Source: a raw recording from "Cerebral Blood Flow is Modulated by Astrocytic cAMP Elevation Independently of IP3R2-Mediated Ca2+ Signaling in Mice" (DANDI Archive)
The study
Astrocytes wrap the brain's blood vessels. The authors ask whether raising astrocyte cAMP with bPAC, a bacterial enzyme that makes cAMP under blue light, changes vessel diameter, and whether calcium release through IP3R2 is needed.

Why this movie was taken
It is one of many recordings, from the comparison group for the bPAC mice: an awake 12-week-old male. The metadata's subject description names an Itpr2 (IP3R2 gene) mutant line, so the exact genotype is unsure. Somatosensory cortex is seen from above with a one-photon macroscope; albumin-mScarlet labels plasma, so surface vessels are bright. Left: fluorescence. Right: smoothed change from the first 14 s, -5% (black) to +5% (white), mid-grey none. Bright lines along both walls mean widening, dark lines narrowing; one bright and one dark wall means movement. Blue light is on at 14.2-15.2 s; its leak into the camera can dim all vessels. The clip runs 0-89.4 s, 150 frames about 0.6 s apart, each averaging three raw frames, an excerpt of a longer recording. Small sideways shifts and broad brightness changes were corrected; slow even vessel brightening can come from background bleaching. Scale not recorded.

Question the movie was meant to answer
In a control mouse, do surface vessels change diameter at any time around a 1 s blue-light pulse, and if so which, when and in which direction?

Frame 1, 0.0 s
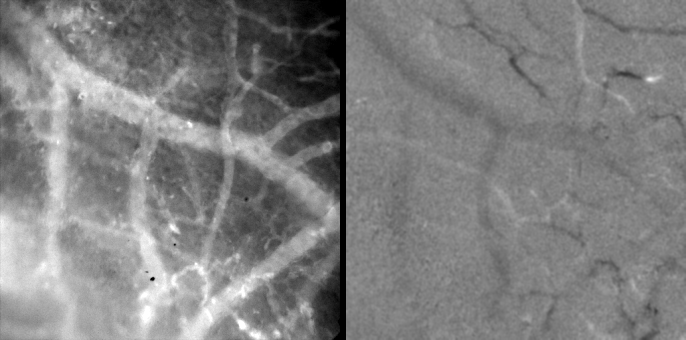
Pial vessels on the somatosensory cortex carry albumin-mScarlet in their plasma, so the signal fills the lumen and excludes red cells. The broad trunk, joined by several wide branches, is probably a draining vein. The slimmer vessel crossing it and the fine branches beyond may include arterioles, but shape alone cannot settle this. Arteriolar smooth muscle sets calibre through its calcium and contractile tone, adjusted by neurons, endothelium and probably astrocyte endfeet, whereas veins have little muscle and change less. In an awake mouse, arousal, movement and spontaneous vasomotion also shift that tone.

Blue light at 14.2 s would drive cAMP production in astrocytes carrying bPAC. As a comparison animal, this mouse tests what light and spontaneous activity do alone; its uncertain Itpr2 genotype limits conclusions about IP3R2.

Before the pulse, the large vessels show no clear paired wall lines, so their calibre sits near the baseline mean. The trunk's faint, even darkness fits background drift better than narrowing. Several fine upper vessels are already darker than their mean, while the upper stem that meets the slim crossing vessel is brighter and the crossing vessel itself is near its mean, so the small vessels are not at a fixed level. Those whole-lumen differences could reflect calibre, red-cell content or slight shifts in position or focus.

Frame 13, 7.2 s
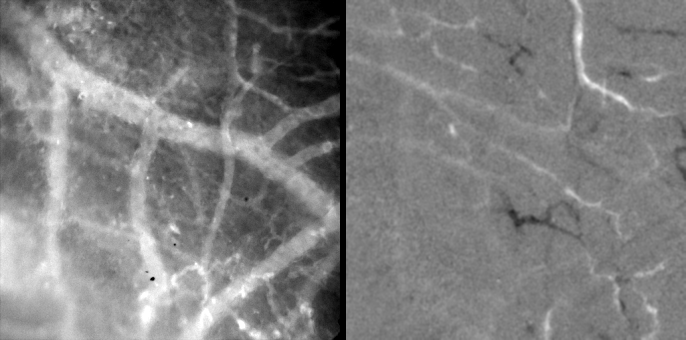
Before any light, the small surface vessels keep changing their plasma signal, most simply because red cells and plasma pass through them in shifting proportions. The upper stem beside the slim crossing vessel and its right-hand branch start brighter than their mean, turn darker by 3.6 s, and are strongly bright at 7.2 s. A fine vessel below the trunk goes the other way, bright at 3.6 s and dark now, so one shared drive or global drift is unlikely.

These changes fill whole lumens, and at 7.2 s the bright stem continues as a thin streak along the segment below, then along the trunk. This could be plasma-rich blood leaving the stem as an unmixed laminar stream, which would make the stem a draining venule, or simply a fine vessel lying beside the wider one.

Just below the trunk, the slim crossing vessel shows faint dark wall pairs at 3.6 s and faint bright pairs at 4.8-5.4 s, a swing of several per cent in apparent width that is gone by 7.2 s. Slight spontaneous vasomotion is therefore possible before any light, though the change is close to the noise. The large vessels show no sustained paired wall change.

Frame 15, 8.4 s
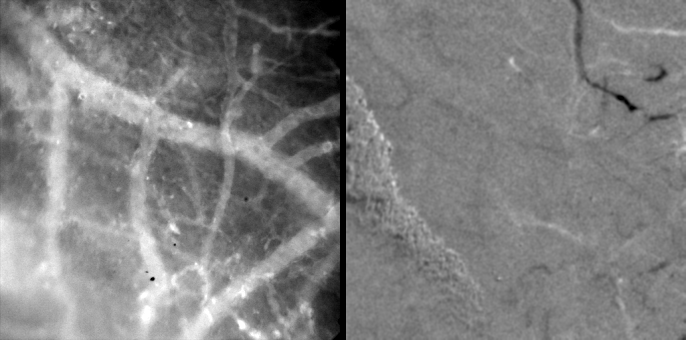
Blood content in the upper stem has flipped from plasma-rich to red-cell-rich within about a second, still nearly 6 s before the light. Its stem and right-hand branch were bright along their length at 7.2 s. At 7.8 s the stem is already darker and the branch holds short bright and dark stretches in series, as plasma gaps and packed red cells would. By 8.4 s both are dark and the branch has nearly faded from view. A tone change would hardly alternate along one vessel like this, although some narrowing of the branch cannot be excluded.

The uppermost right vessel, which joins the stem near its top, brightens as the stem darkens, as it also did around 4 s. That opposition suggests the two share one blood supply whose plasma goes now to one, now to the other, rather than fluctuating independently.

The thin streak below the stem disappears as the stem loses plasma, so the two are probably connected, without proving flow direction.

The large vessels show no paired wall change. A grainy patch cutting across vessels and tissue alike on the left is probably optical, and walls there cannot be judged.

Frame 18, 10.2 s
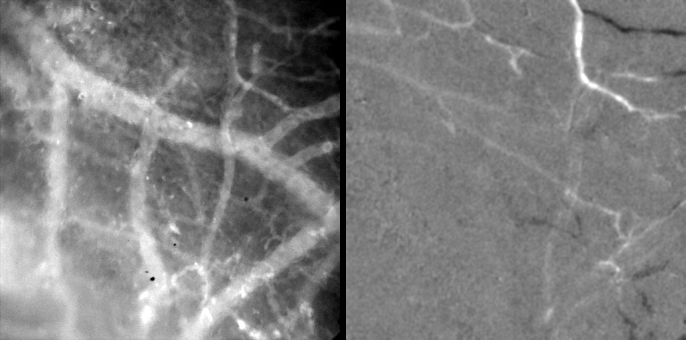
The slim crossing vessel and the lower large vessel it meets may widen slightly together at 9.0-10.2 s, about 4 s before the light. Each gains roughly 4% in apparent width and then loses it by 11 s, while the trunk does not. The change is close to the noise and clearer along one wall of the lower vessel, so it is only suggestive of spontaneous vasomotion.

The upper stem swings back to plasma-rich. Stem and right-hand branch stay dark at 9.0 s. By 9.6 s the far part of the branch has recovered while the stem and junction remain dark, and by 10.2 s both are strongly bright, the stem slightly beaded. Such an abrupt reversal fits a red-cell-rich stretch giving way to plasma better than a change in muscle tone. The segment below shows only faint, thin streaks although the stem is as bright as at 7.2 s, which weakens the idea that the stem drains through it: flow could be slow or intermittent, or run from stem into branch.

The uppermost right vessel goes from bright to dark, again opposite to the stem. The grainy left patch has cleared, and the large vessels there show no paired wall change.

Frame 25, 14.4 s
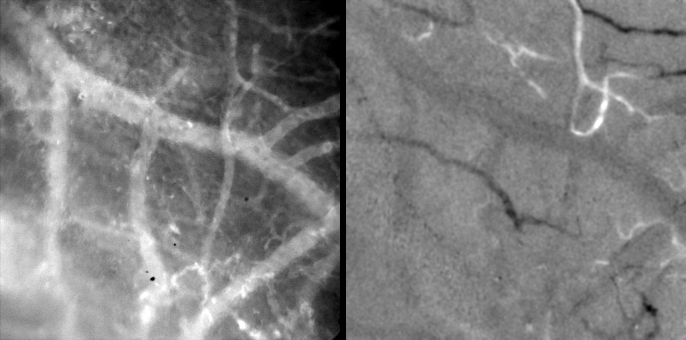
Plasma-rich and red-cell-rich stretches keep replacing each other in the small vessels right up to the light, and a fine looped vessel now shows a possible flow direction. Plasma fills its upper limb at 13.2 s, extends across the slim vessel's branch and down by 13.8 s, and reaches the segment beside the trunk by 14.4 s; 10.2-11.4 s ran similarly. Blood probably moves toward that segment, as in a draining venule, though sparse sampling could mislead.

The slim stem fades to slightly dark by 12.0 s while the far branch stays bright, then is bright again by 13.8 s. The branch tends to clear after the stem but fill before it, so flow direction here remains open.

A fine vessel below the trunk darkens at 10.8 s, recovers by 12.0 s and is dark again by 13.8 s, before the pulse, so light did not cause this.

At 14.4 s, just into the pulse, the large vessels dim evenly without paired wall lines: probably camera leak, not constriction.

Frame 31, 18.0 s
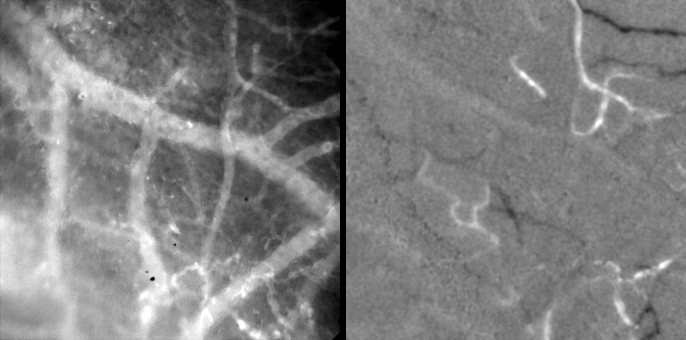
The large vessels recover as soon as the light ends and show no diameter response over the next 3 s. Their even dimming at 14.4-15.0 s is gone by 15.6 s, and the trunk is then at or slightly above its mean without paired wall lines. Muscle tone would hardly reverse so fast across all these vessels, which supports camera leak.

The small vessels keep exchanging plasma and red cells. The fine vessel below the trunk loses its darkness in its left part by 15.0 s, while the darkness lingers farther along and weakens unevenly by 18.0 s, probably as a packed red-cell stretch clears. A nearby capillary fills with plasma at 15.0 s, fades, then refills by 17.4 s.

The slim stem and its branch now stay plasma-rich throughout, steadier than before, but this began by 13.8 s, before the pulse. Fine vessels beside the lower large vessel brighten from 15.0-15.6 s. Light could contribute there, but similar swings preceded it, and these lumens are too narrow to separate filling from slight widening.

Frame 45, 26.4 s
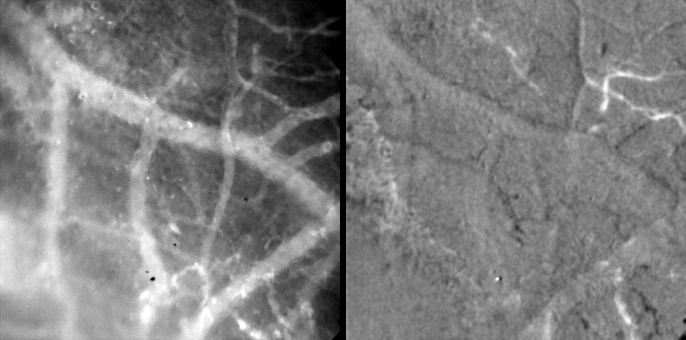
Several small vessels change their blood content within about 2 s of each other some 10 s after the light, while the large vessels still show no clear diameter response. Until 23.4 s the pattern largely holds: the slim stem and its branch stay plasma-rich, and the uppermost right vessel stays red-cell-rich. The stem then loses its plasma at 24.0-24.6 s, regains it at 25.2-25.8 s and loses it again at 26.4 s, when the lower loop also empties and the far branches remain bright. The uppermost right vessel has climbed back to its mean by 25.2 s, and the bright capillary below the trunk has returned to its own.

A shared disturbance, perhaps movement or arousal, may have redistributed flow; the grainy left patch returns, as it did around the 8.4 s flip, so brain motion or defocus may contribute.

The stem now has a dark wall beside a thin bright line, and the trunk is faintly brighter across its lumen with a dark edge on the side facing the stem. These unequal edges fit displacement better than dilation or constriction. The delay and the similar pre-light episode give no good reason to credit the pulse.

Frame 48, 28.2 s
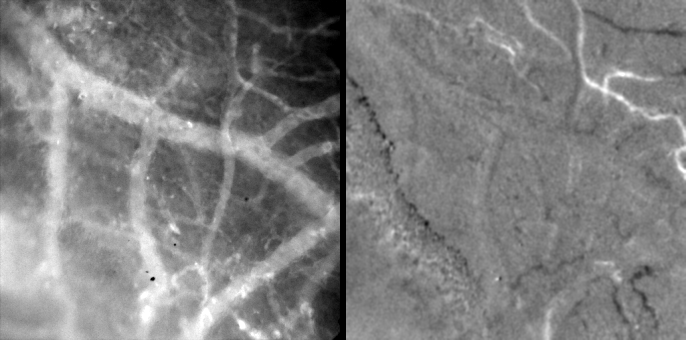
Small vessels keep swapping plasma for red cells, and the stem's loss of plasma turns out to be brief. It still has one dark edge at 27.6 s, then by 28.2 s plasma fills it and the near part of its branch. The uppermost right vessel turns red-cell-rich at that moment, as a fine vessel beside the lower large one did by 27.0 s. The lower loop's plasma retreats toward its upper limb by 27.6 s and only starts to return at 28.2 s. This staggering weakens the idea of one shared disturbance redistributing flow.

From 27.0 s plasma also outlines the rim of a rounded lumen at the branch's far end, before the stem refills. Perhaps plasma enters a larger vessel there and stays near its wall; flow direction remains open.

Below the trunk, the crossing vessel carries two faint parallel bright lines at 27.0-28.2 s, and the lower large vessel also looks slightly wider, each by about 3-5%. Since the trunk does not follow, slight shared widening is possible, but it is no larger than the fluctuation near 10 s, before the light. The trunk's dark edge fades, while a neighbouring large branch shows unequal edges, favouring displacement. The grainy boundary across the left side is probably optical.

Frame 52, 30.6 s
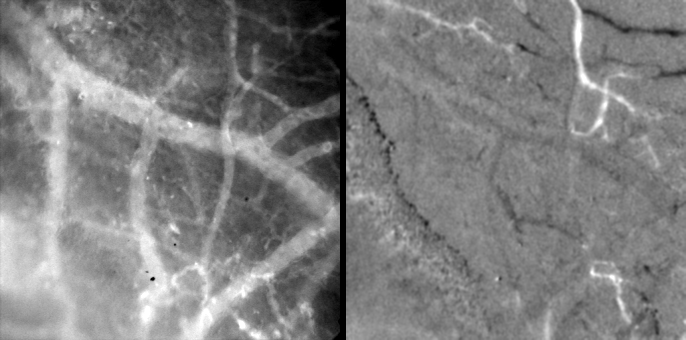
Plasma-rich blood extends again along the fine looped vessel, as it did before the light. It fills the upper limb at 28.2 s, crosses the stem's branch by 28.8 s and reaches the segment beside the trunk by 29.4 s. It had withdrawn toward the upper limb only about 2 s earlier, so the boundary between plasma-rich and cell-rich blood moves both ways here, and its advance cannot by itself be read as flow direction. A faint streak becomes clearer between the loop's end and the stem, so the two are probably connected.

The branch's far end loses its bright rim between 28.8 and 30.6 s, while the stem stays plasma-rich. That could suit a venule collecting blood toward the stem, but an outflow that is simply turning cell-rich at its far end would look alike, so direction stays open.

The fine vessel below the trunk darkens at 30.6 s, as before light. The crossing vessel's parallel lines vanish by 28.8 s, so any widening was not sustained. Large vessels show only weak, unpaired edges, with no clear diameter response.

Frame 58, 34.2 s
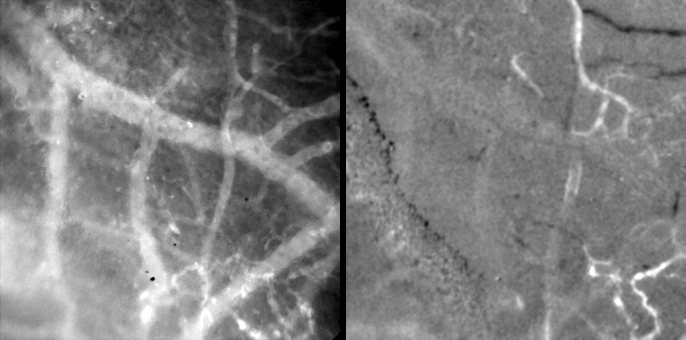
The slim crossing vessel probably widens just below the trunk at 33.6-34.2 s, about 19 s after the light. Paired bright lines mark both walls there, both edges move outward, and apparent width rises by about 8-9%, falling to 3-4% farther along. The lower large vessel gains at most 2% and the trunk none. Similar but weaker pairs came near 28 s. A surge of near-wall plasma could contribute, because the lumen brightens too.

Just before, plasma briefly fills many fine surface vessels at once. From 31.2 s a long, fine vessel beside the trunk, a thin one above it and another rung of the slim stem's branch fill. By 33.0-33.6 s the first two have largely faded, while the rungs persist. Such a brief, widespread change suggests a shared shift in flow or red-cell distribution, though slight movement may contribute, since the trunk's edges change unequally.

The segment between loop and stem fills by 31.2 s, then turns faintly dark at 34.2 s while both remain bright. That weakens the idea of loop plasma flowing through it toward the stem. The fine vessel below the trunk loses most of its darkness by 33.6 s. No broad vessel shows a clear paired wall response.

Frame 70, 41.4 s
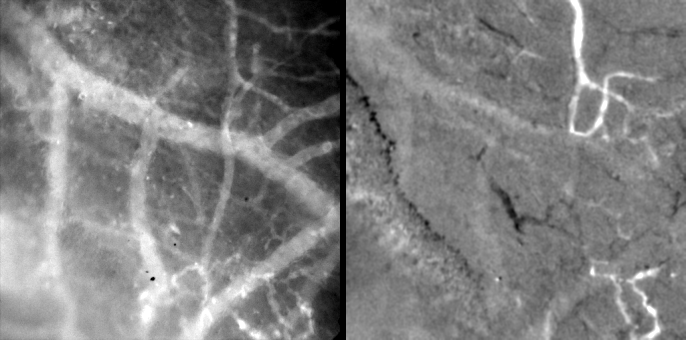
A similar redistribution of plasma and red cells occurs twice, near 35.4 and 41.4 s, so a shared, intermittent influence on small-vessel flow again looks plausible. Both times the fine vessel below the trunk turns red-cell-rich, while a capillary meeting the crossing vessel fills with plasma. The trunk brightens too, but without matched wall lines; slight brain movement could therefore contribute, and dilation is not shown.

The crossing vessel's paired lines persist at 34.8 s and are gone by 35.4 s, so its probable widening lasted only about 2 s. They leave a bright spot where that capillary joins; whether plasma enters or leaves there is unclear.

The segment between loop and stem stays dim until it fills strongly at 41.4 s, reconnecting two lumens that were already plasma-rich; this cannot settle its flow direction. The uppermost right vessel stays red-cell-rich through 39.0 s, then nearly returns to its mean. About 26 s after the light, the large vessels show no clear diameter response.

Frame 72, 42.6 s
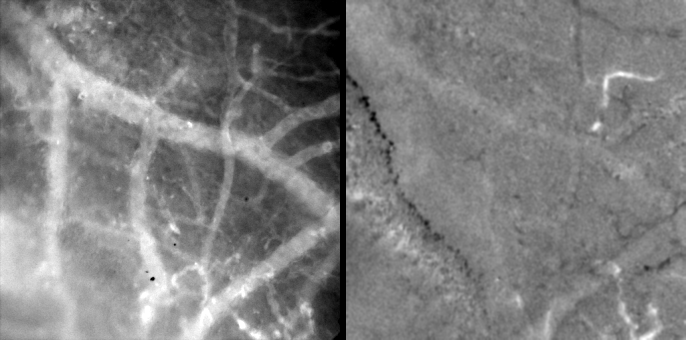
The short-lived redistribution of blood around 41.4 s reverses within about a second, as red-cell-rich blood replaces plasma in several small vessels. By 42.0 s the stem and the segment joining it to the loop have lost most of their excess plasma, while the branch only fades. By 42.6 s the branch has lost it too, and the stem is slightly dark. Stem clearing before branch would suit inflow from stem to branch, as in an arteriole, so it weakens my 30.6 s venule reading.

The loop holds its plasma longest. By 42.6 s its descending limb has a gap with a short bright stretch beyond it, probably packed red cells between plasma plugs rather than focal constriction.

The fine vessel below the trunk loses its darkness by 42.0 s, and the trunk's faint brightness weakens, so the disturbance was brief and shared. Patchy dark lines beside the lower large vessel are too irregular to show narrowing; no clear large-vessel diameter response follows the light.

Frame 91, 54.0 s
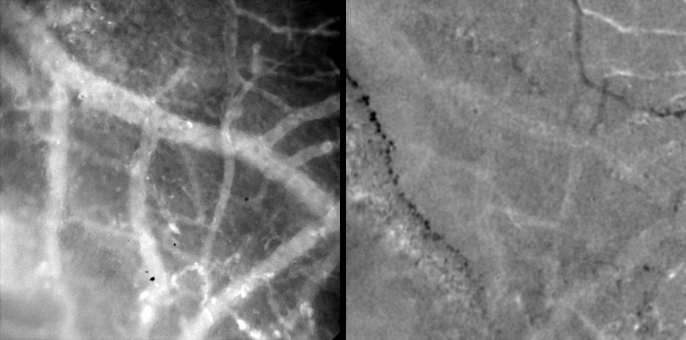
The slim crossing vessel widens briefly at 46.2 s, about 31 s after the light. Paired bright lines follow both walls below the trunk and reappear just above it; apparent width peaks about 9-10% above baseline, is rising at 45.6 s and is back by 48.0 s. This is longer in extent than the pair near 34 s, although a brief plasma surge may add to it. The lower large vessel gains lines along both walls at the same moment and looks about 4-5% wider, while the trunk does not change, arguing against general defocus. Spontaneous relaxation of arteriolar muscle in one connected tree, perhaps with arousal or movement, would explain this better than the distant pulse.

By 52.2-52.8 s the stretch above the trunk has faint dark edges and the crossing vessel looks 3-6% narrower, but below the trunk only one wall is dark, so a swing to narrowing is uncertain; it is gone by 53.4 s.

The loop's plasma extends downward from 45.6 s, reaches farthest at 48.6 s, then clears from its trunk end backward by 52.2 s, so the boundary again moves both ways. The stem and its branch become red-cell-rich by 54.0 s.

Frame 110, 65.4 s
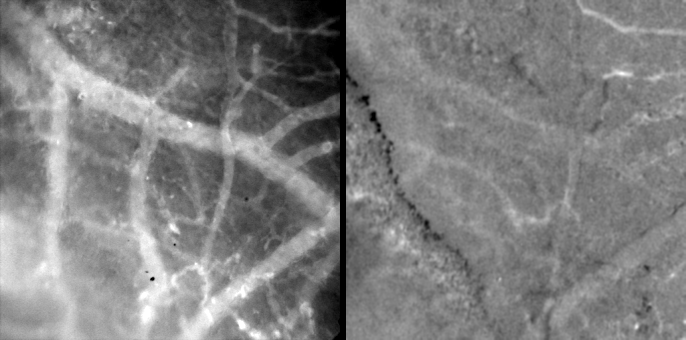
The stem and the uppermost right vessel keep trading plasma and red cells, probably because blood divides unevenly where they meet. The stem is red-cell-rich through 55.8 s while its neighbour is plasma-rich. By 60.0 s the stem and its branch are full of plasma and the neighbour is near its mean, and at 61.8 s this flips back. Similar opposite swings came before the light (8.4-10.2 s), so the light is not needed for them. Both are mildly plasma-rich at 63.6 s, so the coupling is loose.

The loop's upper limb stays plasma-rich throughout, while its descending limb is dark by 63.6 s. The fine vessel below the trunk darkens at 60.0 s and refills by 65.4 s.

The crossing vessel does not repeat the strong widening of 46.2 s. At 58.2-58.8 s it and the lower large vessel gain about 3-5% in apparent width for a second or so, a possible small dilation near the noise. Later, below the trunk, one dark wall beside a brighter lumen suggests sideways displacement. At 60.0-61.8 s only one dark wall remains, so slight narrowing is possible but unproven. The lower vessel's dark edge is also unpaired, and the trunk brightens evenly, so no sustained calibre change is shown.

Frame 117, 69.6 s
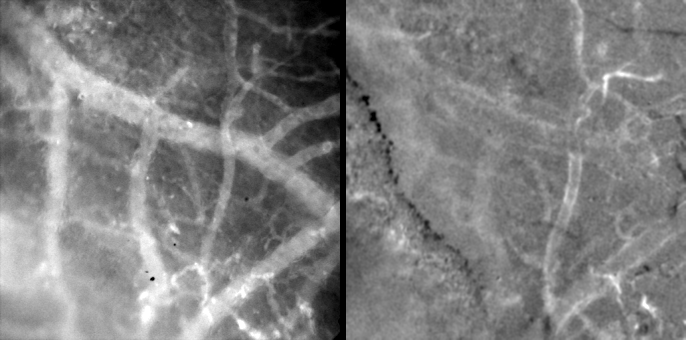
The slim crossing vessel and the lower large vessel it meets dilate together, about 53 s after the light ended. At 67.2 s the crossing vessel has only one dark wall below the trunk. By 68.4 s paired bright lines mark both walls nearest the trunk, and at 69.0 s they continue to its lower end; apparent width peaks there at about 14% above baseline and is still about 11% up at 69.6 s. This repeats the 46.2 s episode more strongly and for longer; a plasma surge may add to it but would not by itself push both edges outward.

The lower large vessel gains lines along both walls at 69.0 s, widening by about 7-8%, and is still about 6% wider at 69.6 s although one line is weaker. The trunk brightens mainly along one edge and changes by only about 1%. That two connected vessels widen while the trunk does not suggests both are arterial. The fast onset fits arteriolar muscle relaxing, perhaps with arousal or movement, and the delay makes the pulse an unlikely cause.

Small-vessel blood content shifts too: the stem refills with plasma by 69.6 s, the uppermost right vessel loses it and turns slightly dark, and the fine vessel below the trunk fades.

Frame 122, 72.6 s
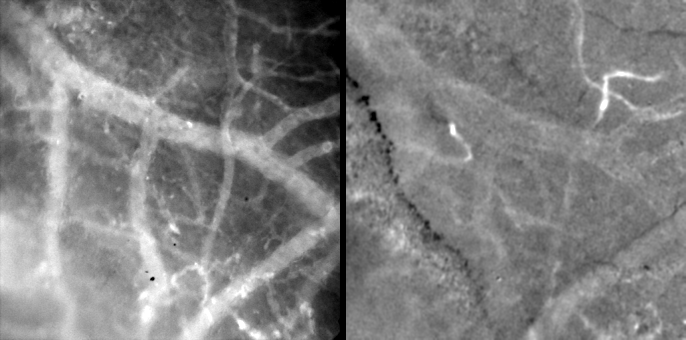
The slim crossing vessel gives up its dilation within seconds. Its two wall lines weaken by 70.2 s, when about half the widening is gone, merge into a faint, patchy lumen signal by 70.8 s and are mostly gone by 72.6 s, without the paired dark lines of narrowing. The lower large vessel returns to its baseline width over the same 3 s, keeping one dark edge beside a brighter lumen. Such a short, shared excursion fits spontaneous arteriolar relaxation followed by recovery of tone.

In the loop, the plasma boundary creeps down the descending limb from 69.6 s but has not yet reached the segment beside the trunk by 72.6 s, slower than the advances at 13 and 28 s. Such a slow boundary is hard to equate with blood simply passing through; it may mark where plasma-rich and cell-rich streams meet, shifting as the stem's branch fills and empties.

The stem loses its plasma by 70.8 s and refills at 72.6 s as the uppermost right vessel darkens, again in opposition. A hooked capillary beside the trunk also fills, starting at its bend at 71.4 s.

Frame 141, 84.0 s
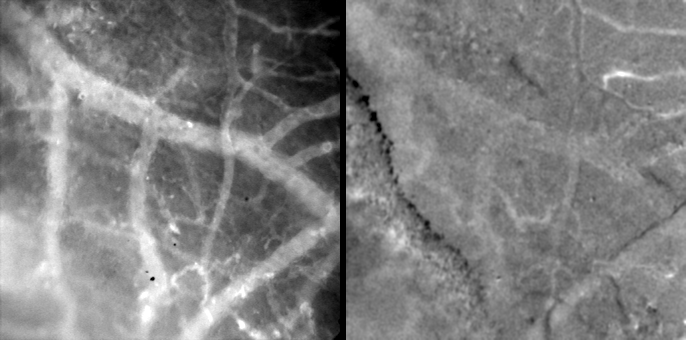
The slim crossing vessel probably dilates again at 80.4-82.2 s, about 66 s after the light ended. It brightens along its length, strongest along one wall, and both edges move outward: apparent width peaks about 8% above baseline at 81.0 s and is back by 82.8 s. The lower large vessel looks about 4% wider at 81.0 s, while the trunk stays within 1%. This is weaker and less evenly paired than near 69 s, but it is shared in the same way and comes only 12 s after it.

Plasma and red cells keep being redistributed through the small vessels. Below the trunk, the capillary meeting the crossing vessel shows two routes: plasma marks the straight one at 72.6 s, the upturned limb at 73.8 s, both at 74.4 s, the straight one at 75.0-75.6 s, the upturned limb at 76.2 s, the straight one again at 78.0-78.6 s, and the upturned limb at 79.8 and 84.0 s, with neither at 82.8 s. Shifting flow or uneven red-cell partition at a junction would explain this; whether the routes split or merge is unclear.

The stem fills strongly at 76.8-77.4 s and weakly at 79.8 s, and is thin or dark when the uppermost right vessel is plasma-rich, supporting their opposition. The loop's descending limb empties, refills and empties again, while its upper limb stays plasma-rich.

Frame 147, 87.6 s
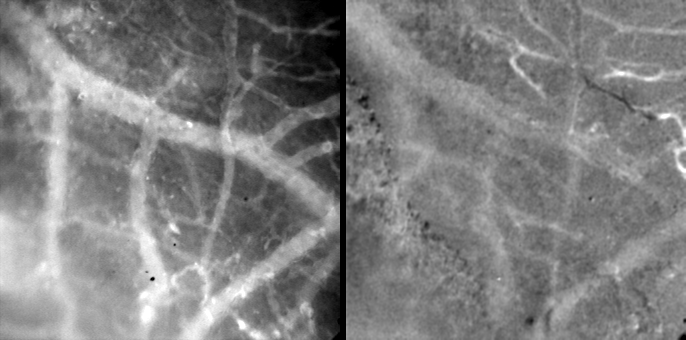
Red-cell-rich blood displaces plasma outward along the stem's branch, the clearest evidence yet of flow away from the stem. Plasma fills the branch by 84.6 s and the stem strongly by 85.2 s. By 87.0 s the branch darkens partway along while plasma advances past its far end, and by 87.6 s the branch is dark from the stem outward and plasma outlines the rounded lumen. The near-wall rim fits an unmixed inflow joining a larger vessel, probably a vein. This argues against the 30.6 s alternative that blood there collects toward the stem.

The uppermost right vessel again opposes the stem, darkening as it fills and recovering as it empties. The loop's plasma boundary moves down its descending limb, getting nearest the trunk at 85.8-86.4 s, then withdraws by 87.6 s as the branch turns cell-rich, so it follows the branch's blood content rather than giving a direction.

Around 87 s the trunk, its branches and the crossing vessel brighten across their lumens while the lower large vessel's dark edge and the grainy left boundary weaken. Without sustained paired walls, displacement or focus fits better than dilation.

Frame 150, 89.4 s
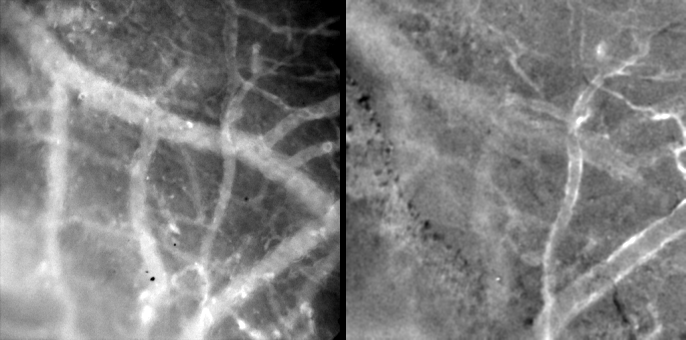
The slim crossing vessel and the lower large vessel it meets dilate together, about 73 s after the light ended. By 88.2 s paired bright lines mark the crossing vessel's walls below the trunk. They strengthen and reach the stretch above the trunk and its upper branches by 89.4 s, while the lower large vessel, bright mainly along one wall at 88.2 s, has both walls lined by 88.8 s. Apparent width is still rising in the last frame, about 14-17% above baseline in the crossing vessel and 13% in the lower one. A side branch along the trunk gains paired lines too. The trunk itself and the left-hand vessels stay within about 1-2%, arguing against defocus or general displacement.

This selective widening suggests these vessels belong to one arterial tree, and the trunk is probably a vein. The widening tree runs past the stem toward the upper right branches rather than into it, so the stem is probably a separate vessel. Smooth muscle probably relaxes along that tree, perhaps with arousal or movement. It is the strongest in a series with the dilations near 46, 69 and 81 s, and the long delay favours spontaneous vasomotion over the pulse; recovery lies beyond the clip.

The stem's branch, red-cell-rich until 88.8 s, refills with plasma by 89.4 s.

